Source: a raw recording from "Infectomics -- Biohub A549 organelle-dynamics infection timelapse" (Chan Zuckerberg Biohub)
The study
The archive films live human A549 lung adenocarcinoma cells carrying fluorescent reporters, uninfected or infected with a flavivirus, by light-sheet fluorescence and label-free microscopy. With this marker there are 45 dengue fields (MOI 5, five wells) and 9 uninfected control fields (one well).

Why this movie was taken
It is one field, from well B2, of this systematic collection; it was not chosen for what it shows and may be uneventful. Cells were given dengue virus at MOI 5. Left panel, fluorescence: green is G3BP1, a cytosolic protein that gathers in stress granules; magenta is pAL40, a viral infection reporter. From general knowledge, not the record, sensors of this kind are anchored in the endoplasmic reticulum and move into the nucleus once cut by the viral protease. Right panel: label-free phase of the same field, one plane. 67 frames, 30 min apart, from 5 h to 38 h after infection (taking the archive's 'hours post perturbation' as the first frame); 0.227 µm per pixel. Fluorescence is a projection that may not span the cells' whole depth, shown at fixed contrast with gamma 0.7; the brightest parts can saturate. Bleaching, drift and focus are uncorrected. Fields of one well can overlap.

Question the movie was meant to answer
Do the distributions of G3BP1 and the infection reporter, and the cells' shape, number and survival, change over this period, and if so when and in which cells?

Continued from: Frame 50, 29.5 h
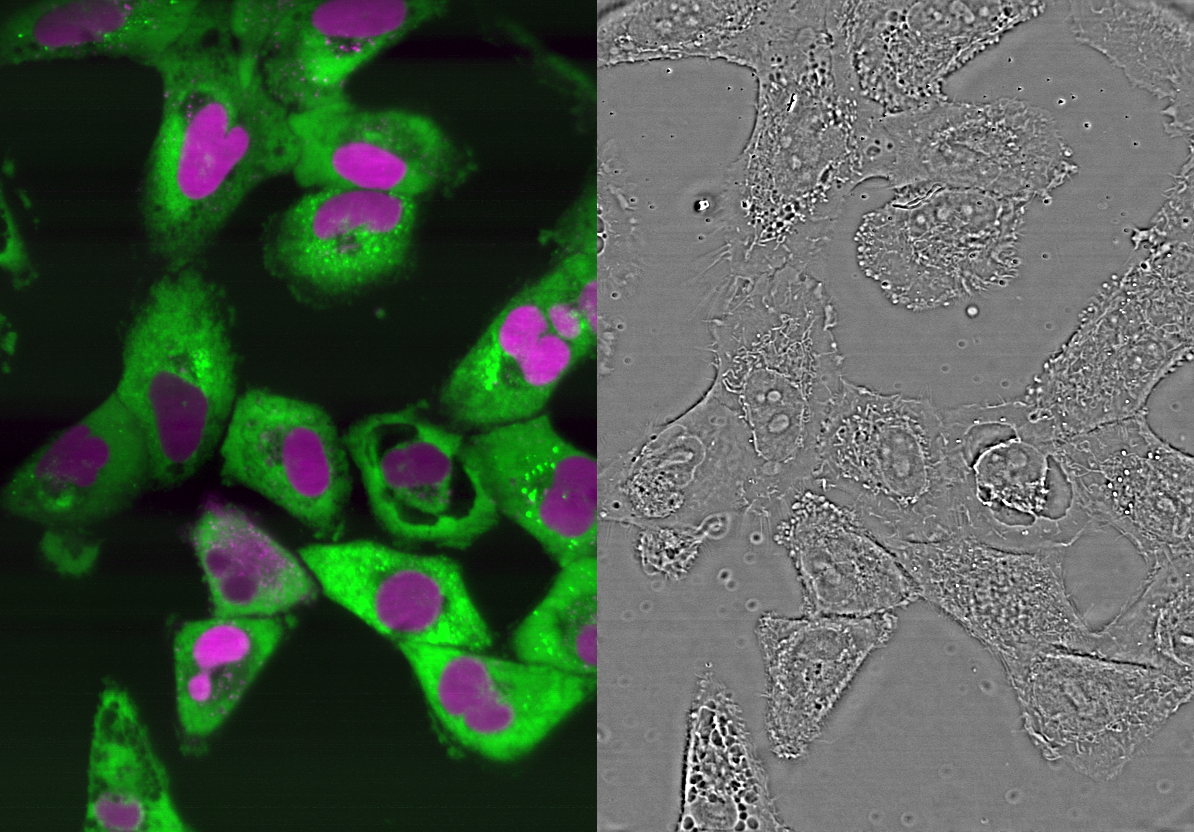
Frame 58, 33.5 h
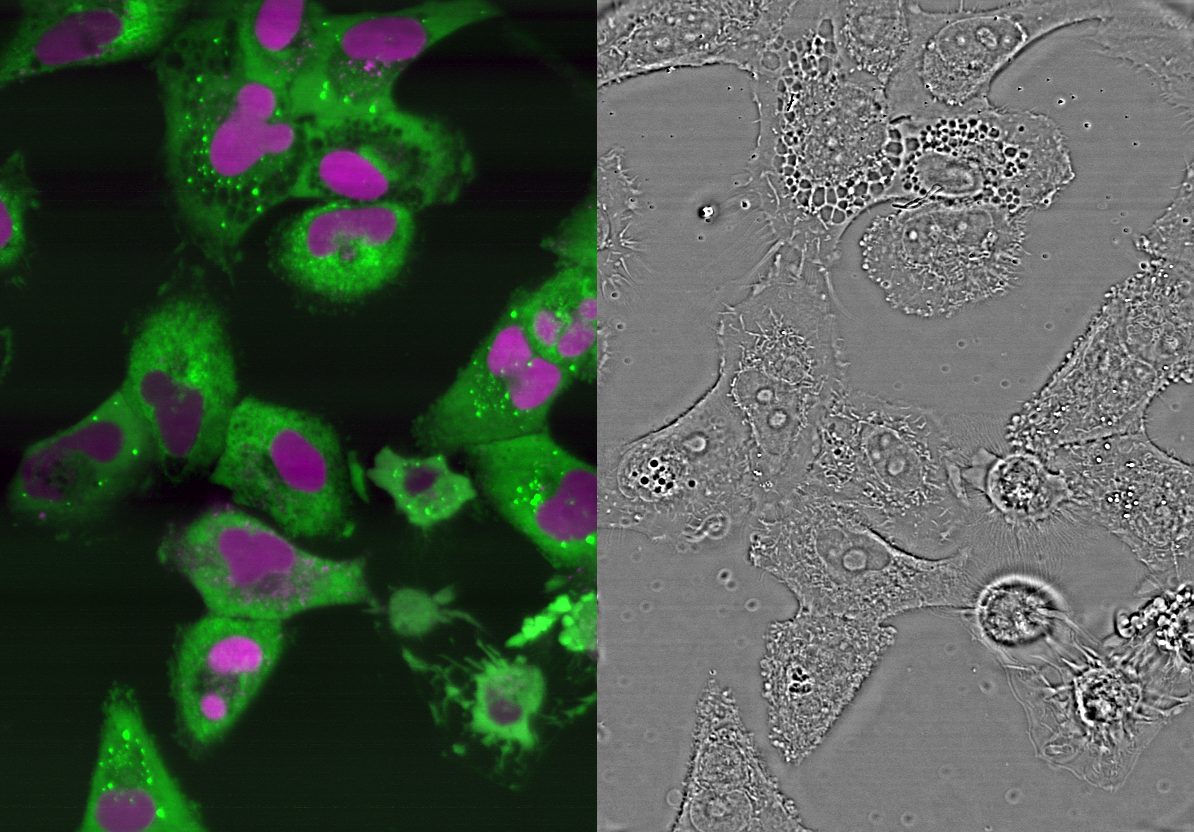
Cell death has begun: three nearby cells in the lower right collapse between 32 and 33.5 h. The lower cell of the lower chain shrinks onto retraction fibres from 32 h. By 33.5 h the right central cell has collapsed and the right-edge chain neighbour bulges G3BP1-rich blebs. Falling nuclear pAL40 in the first two suggests leaky nuclear envelopes or plasma membranes; blebbing suits apoptosis, but neither is proven. Cells with brighter nuclear pAL40 survive, so reporter level does not predict death.

The upper chain cell does something different: it contracts at 30 h, its nuclear pAL40 disperses through the cell by 30.5 h, and it becomes a smooth, phase-bright sphere on retraction fibres. These are the marks of entry into mitosis, as in the dividing cells seen earlier. It stays round to 33.5 h without dividing, so mitosis appears prolonged, though its death is not excluded.

The right central cell first lost its vacuoles by about 31 h and formed granules by 33 h. The foamy lower-left cell clears by 31 h and gains foci by 31.5 h, so condensation can follow recovery from vacuolation. The multilobed daughter reforms discrete foci. The upper-left cell, previously granule-free, now combines granules with extensive vacuoles, and its right neighbour vacuolates too. The former blebber with a dark nucleus finally fills it with pAL40, probably late cleavage.

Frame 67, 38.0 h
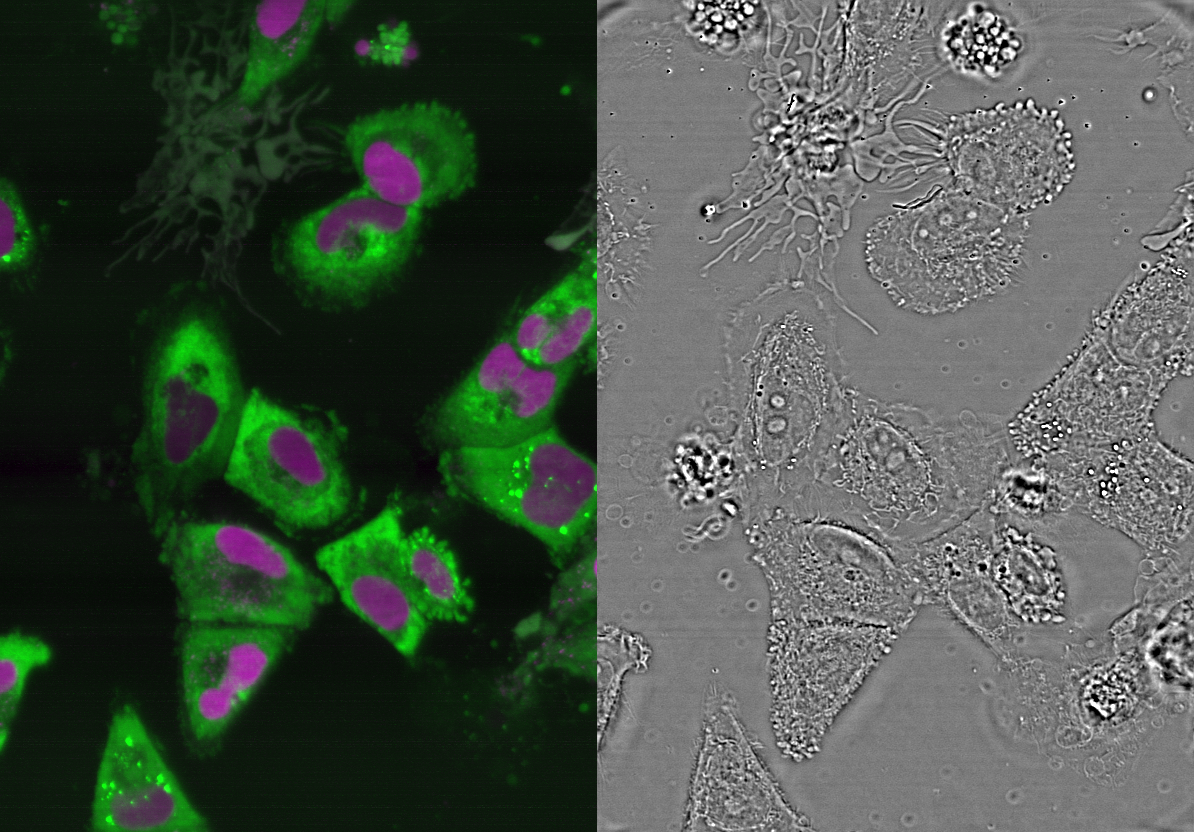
Death spreads while some infected cells still recover or divide. The far-left cell collapses into blebs by 34 h; the pAL40-bright upper-left cell follows by 35 h, the corner cell by 36 h and the top cell by 37 h, leaving pAL40-labelled fragments. This blebbing and fragmentation fits apoptosis. The right central cell and the lower cell of the chain balloon and lose G3BP1 by 36 h, as if their membranes rupture, probably secondary necrosis.

The rounded upper chain cell blebs at 35 h, and two attached, single-nucleus cells occupy its place by 35.5 h, so it probably completed a mitosis lasting about five hours. Its dim reporters while round may reflect rounding beyond the projection. One daughter is still blebbing at 38 h, so its survival is uncertain.

Vacuolation does not decide fate. The upper-left cell dies while vacuolated, but its right neighbour recovers; the left central cell vacuolates by 35 h and the dim-nucleus cell by 35.5–36 h, and both largely clear by 38 h. Granules persist in the right-edge and lowermost-left cells but fade in the multilobed daughter.

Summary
These A549 cells report two sides of dengue infection: G3BP1 condenses into granules, probably as translation stalls, and pAL40 enters the nucleus, probably once viral protease cuts it. At 5 h G3BP1 was diffuse and nuclei were dark for pAL40. Nuclear pAL40 rose from about 7–8 h, at different times in different cells, while cells kept dividing. From 19 h some cells formed G3BP1 foci, and more followed by 24–25 h, often within one 30 min interval. Some cells kept granules for many hours; others dissolved them, as the left central cell did between about 27 and 29 h. Large vacuoles appeared from 25 h and often cleared within two to three hours. Cells began to collapse at about 32–33.5 h, and death spread through 37 h by blebbing, fragmentation or ballooning with loss of G3BP1. At 38 h many pAL40-positive cells remained attached, some with granules. Viral spread and innate signalling, which might explain this unevenness, were not measured.

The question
Yes, all of these features change. In two uninfected fields of one well, nuclei stayed about as dim in pAL40 as their cytoplasm to 38 h, comparable G3BP1 granules were not seen, and most cells stayed attached; a second dengue well showed nuclear pAL40, granules, vacuoles and death. Infection is therefore the likely cause, though the pathway is not shown. Nuclear pAL40 is absent at 5 h, uneven at 14 h and widespread by 24.5 h, when the nuclei typically outshine their cytoplasm several-fold. G3BP1 granules first appear at 19 h and are clear at 24.5 h in the upper-centre, right-edge and multilobed cells. Vacuolated shapes are clear at 29.5 h; death is clear from 33.5 h and extensive at 38 h. Divisions add cells early and once late, and death removes them late, but cells also cross the field edges, so I give no net count. Neither nuclear pAL40, granules nor vacuoles alone predicted death.

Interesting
1. Vacuolation is reversible, and granules can follow it. The far-left cell's vacuoles clear by 27.5 h, although it dies by 34 h; the right neighbour of the upper-left cell recovers and survives. The right central and lower-left cells clear their vacuoles and then form G3BP1 foci. Reversibility is well supported; ER or endosomal origin and any link to granules are guesses. ER and endosome markers, a dextran uptake assay and more uninfected fields would test it.

2. Granule lifetime differs between cells: the right-edge cell retains foci from about 19 to 38 h, whereas the left central cell's last a few hours. This could reflect differing PKR activity or viral suppression, or some foci could be RNase L-dependent bodies, which also contain G3BP1 in A549 cells [PMC13426940]. The difference is clear, the cause unknown. PKR- and RNase L-knockout cells, PABPC1, phospho-eIF2α and dsRNA staining, and a translation reporter would separate these.

3. Mitosis may be prolonged. The upper lower-chain cell stays round for about five hours before two cells occupy its place by 35.5 h; one uninfected cell that I followed took about two hours from rounding to division. An earlier division leaves misshapen daughter nuclei, but uninfected cells also include lobed and multinucleate ones. I am moderately sure of the delay, unsure of a viral cause. Histone and tubulin imaging with many matched controls would test it.

